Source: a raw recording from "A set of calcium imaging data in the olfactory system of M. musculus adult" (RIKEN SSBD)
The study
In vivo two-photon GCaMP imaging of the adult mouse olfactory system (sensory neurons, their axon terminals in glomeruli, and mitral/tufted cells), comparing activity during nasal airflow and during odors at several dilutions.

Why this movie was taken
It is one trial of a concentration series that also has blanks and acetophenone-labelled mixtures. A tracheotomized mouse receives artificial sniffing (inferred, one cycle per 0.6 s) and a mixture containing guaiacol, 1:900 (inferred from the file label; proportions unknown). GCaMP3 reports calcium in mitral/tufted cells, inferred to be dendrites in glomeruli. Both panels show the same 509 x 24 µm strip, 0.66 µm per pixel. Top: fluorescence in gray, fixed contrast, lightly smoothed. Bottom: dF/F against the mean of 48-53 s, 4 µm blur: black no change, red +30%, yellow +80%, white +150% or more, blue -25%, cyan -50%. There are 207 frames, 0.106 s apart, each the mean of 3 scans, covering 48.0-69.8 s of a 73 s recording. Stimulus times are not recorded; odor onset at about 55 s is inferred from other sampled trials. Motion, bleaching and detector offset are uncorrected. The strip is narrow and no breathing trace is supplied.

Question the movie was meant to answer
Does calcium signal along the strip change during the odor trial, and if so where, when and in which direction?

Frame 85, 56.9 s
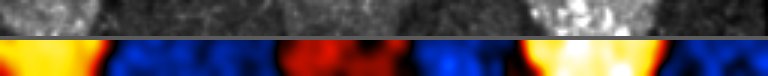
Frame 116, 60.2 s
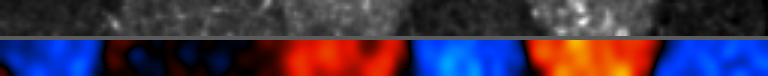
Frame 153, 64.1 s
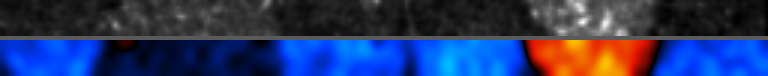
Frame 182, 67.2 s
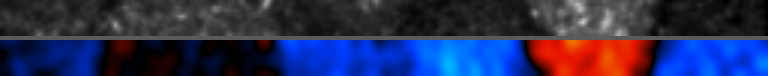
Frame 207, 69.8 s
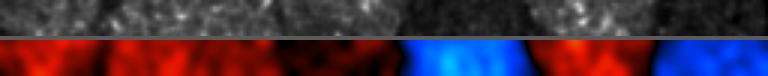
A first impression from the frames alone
The one lastingly excited glomerulus sits between the two longest-suppressed ones, and recovery is later nearer to it. Seen: the patch and leading end are excited at 55.4 s, then fall below baseline by 56.5-56.9 s while the territory between them surges. They are still about 20-35% below baseline at 69.8 s, when that territory is still excited. The opposite end and the middle's neighbours, farthest away, regain strong pulses first, the middle follows, the leading end shows only faint pulses and the patch none. Inference: lateral inhibition from the strong glomerulus, through periglomerular, short-axon or granule cells, could outlast the odor and weaken with distance. Against this, in other glomeruli suppressed output cells usually received less glutamate (notes, PMC8059884), so independent sensory adaptation could give the same layout by chance. One strip with six territories cannot decide.

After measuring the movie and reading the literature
Silenced glomeruli show no consistent distance rule
After an odor, two patches beside one strongly active patch of a mouse's olfactory bulb lost their airflow rhythm in four of four odor trials, but the idea that patches nearer the active one recover later held in only one of the four, and the cause of the silence was not tested.

What cannot be decided comes first: these movies contain no measure of sensory input and no manipulation of the strong territory, so the cause of the silence is untested.

The strip crosses six glomerulus-like territories, A to F. Before odor each pulses with every artificial sniff. I recovered dF/F from the colour panel and tracked the 0.6 s pulse, whose presence does not depend on offset.

The reader's description of this movie holds. D and F are excited, fall below baseline by 56.5-56.7 s while E between them surges, and lose their pulses. At the end E is still raised (+0.28), D is silent and F nearly so, and B, A and C have recovered. Loss of pulses in D and F repeats in 4 of 4 odor movies and in 0 of 1 blank.

The spatial rule does not repeat. F lies half as far from E as C does, yet recovers earlier in 3 of 4 odor movies; the claimed order holds in 1 of 4. D and F are equally far from E, but D fails to recover in 4 of 4 while F ends between 0.17 and 1.69 of its baseline pulse. C keeps pulsing while E is strongest and goes silent only near odor end. F regains half its pulse while E is still raised in 3 of 3 trials where it recovers.

Some measurements point the other way. Distance and recovery correlate negatively in 4 of 4 movies, though mostly because of D. F is silent longest in the two trials where E stays excited (12.5, 11.6 against 8.5, 7.0 s). A's silence ranks with E's response. With four trials these links are suggestive at most, and mixture and dilution change with them, but they keep some influence of E possible.

The account I prefer, at about even odds, is a glomerulus-specific loss of airflow-driven sensory input. It agrees with suppressed output usually accompanying suppressed glutamate (PMC8059884) and with peripheral habituation (PMC4585128). Simple adaptation to a territory's own activity is not supported: stronger early peaks do not bring longer silence, and in the 1:8100 trial D rises no more than in the blank yet is equally silent. Inhibition without spatial order (PMC6367436) is the main rival.

Could processing create it? Three-scan averaging, blur and excerpting cannot remove pulses from two territories and spare neighbours. They do limit it: the excerpt ends at 69.8 s, so D's silence is a lower bound; averaging blurs onset order; offset limits depth.

The source paper, probably Iwata and colleagues 2017, was not available; its Figure 6 or S6 may plot these trials. One mouse and one strip leave only a modest result: repeatable, unequal silencing, and a distance rule that failed.

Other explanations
1. Inhibition not ordered by distance, from unseen glomeruli or other bulb circuits, perhaps including E: about 30%. For: sparse, spatially unorganized lateral inhibition is reported (PMC6367436); A's silence ranks with E's response and F's with E's late level; the strip is 24 µm wide. Against: optically mapped inhibition lasted under 50 ms (PMC4801895); suppressed output usually comes with suppressed glutamate (PMC8059884). Untested here.

2. Distance-dependent lateral inhibition from E (the reader's inference): about 10%. For: order in 1 of 4 movies, negative distance correlation in 4 of 4 (n = 5 each), and the E links above. Against: F before C in 3 of 4; D and F differ at equal distance in 4 of 4; C pulses at E's maximum; F recovers while E is raised in 3 of 3. Timing is weaker evidence: D or F leaves its peak before E first exceeds +0.10 in 8 of 8 flank-trials, by 0.1 to 0.4 s (1-4 frames), but indicator lag and decay make this inconclusive, and only D in gua 8100 is below zero before E passes +0.2 (1 of 8).

3. Block or slow afterhyperpolarization in the output cells: about 8%. Against: D in gua 8100 has no excitation beyond the blank step yet is equally silent.

4. Artefact: about 2% for pulse loss. Drift, bleaching or averaging would not abolish pulses in two territories while neighbours keep theirs. A calcium-indicator floor may hide weak residual pulses.

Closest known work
Nearest: PMC8059884 (passages opened). Same: excitatory, adapting and suppressive mitral/tufted calcium dynamics by glomerulus; suppression usually with glutamate suppression; no evidence for widespread surround inhibition. Left as new here: only that in one mouse two neighbouring glomeruli lose their airflow pulses for about 6 to more than 12 s in 4 of 4 odor trials, with unequal recovery.

PMC6367436 (passages opened): lateral inhibition scarce, unorganized, flat to 1 mm. Differs: optogenetic, spiking.

PMC4801895 (passages opened): distance-dependent but non-symmetrical inhibition, under 50 ms. Differs in duration.

PMC4585128 (passages opened): glomerular habituation after 30 s odor, attributed to peripheral adaptation, lasting minutes. Differs: odor responses, not airflow pulses.

PMC11908152 (passages opened): suppression in some mitral/tufted glomeruli grows with excitation in others; modelled by interglomerular inhibition; spatial relation left open. Supports rival 1.

PMC13116878 (passages opened): basal glomerular activity is partly airflow-driven and glomerulus-specific.

PMC7335155 (passages opened): mixture antagonism in receptor neurons.

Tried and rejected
Distance against recovery: rho -0.87, -0.60, -0.67, -0.60 (n = 5 territories each); the sign is consistent but carried largely by D, and the order fails for F and C in 3 of 4.
Own peak against recovery within trials: rho -0.21 to 0.30, no link. Across trials (n = 4), silence against own peak: A -0.80, B 0.40, C 0.40, D -0.77 (a tie artefact: 12.5, 12.5, 12.3, 12.5 s), F -0.40. Silence against E during odor: A 0.80, B 0.80, C -0.60, D 0.26, F 0.40. Against E late: A 0.00, B -0.20, C 0.40, D -0.77, F 0.60. None is testable at n = 4.
My earlier idea of a fixed silence duration per glomerulus: dropped, since A and F vary.
Gradient inside D: pulses absent across the 280-335 µm bins, mixed signal only at the 340 µm border.
Concentration scaling: proportions unknown; gua 900 and gua 8100 give similar E responses.
Control: the lock-in finds D and F pulses throughout the blank, plus a brief +0.2 step near 55.2 s, probably a flow or valve effect. A's peaks in acp reach the colour ceiling and are lower bounds. Searches ran out.

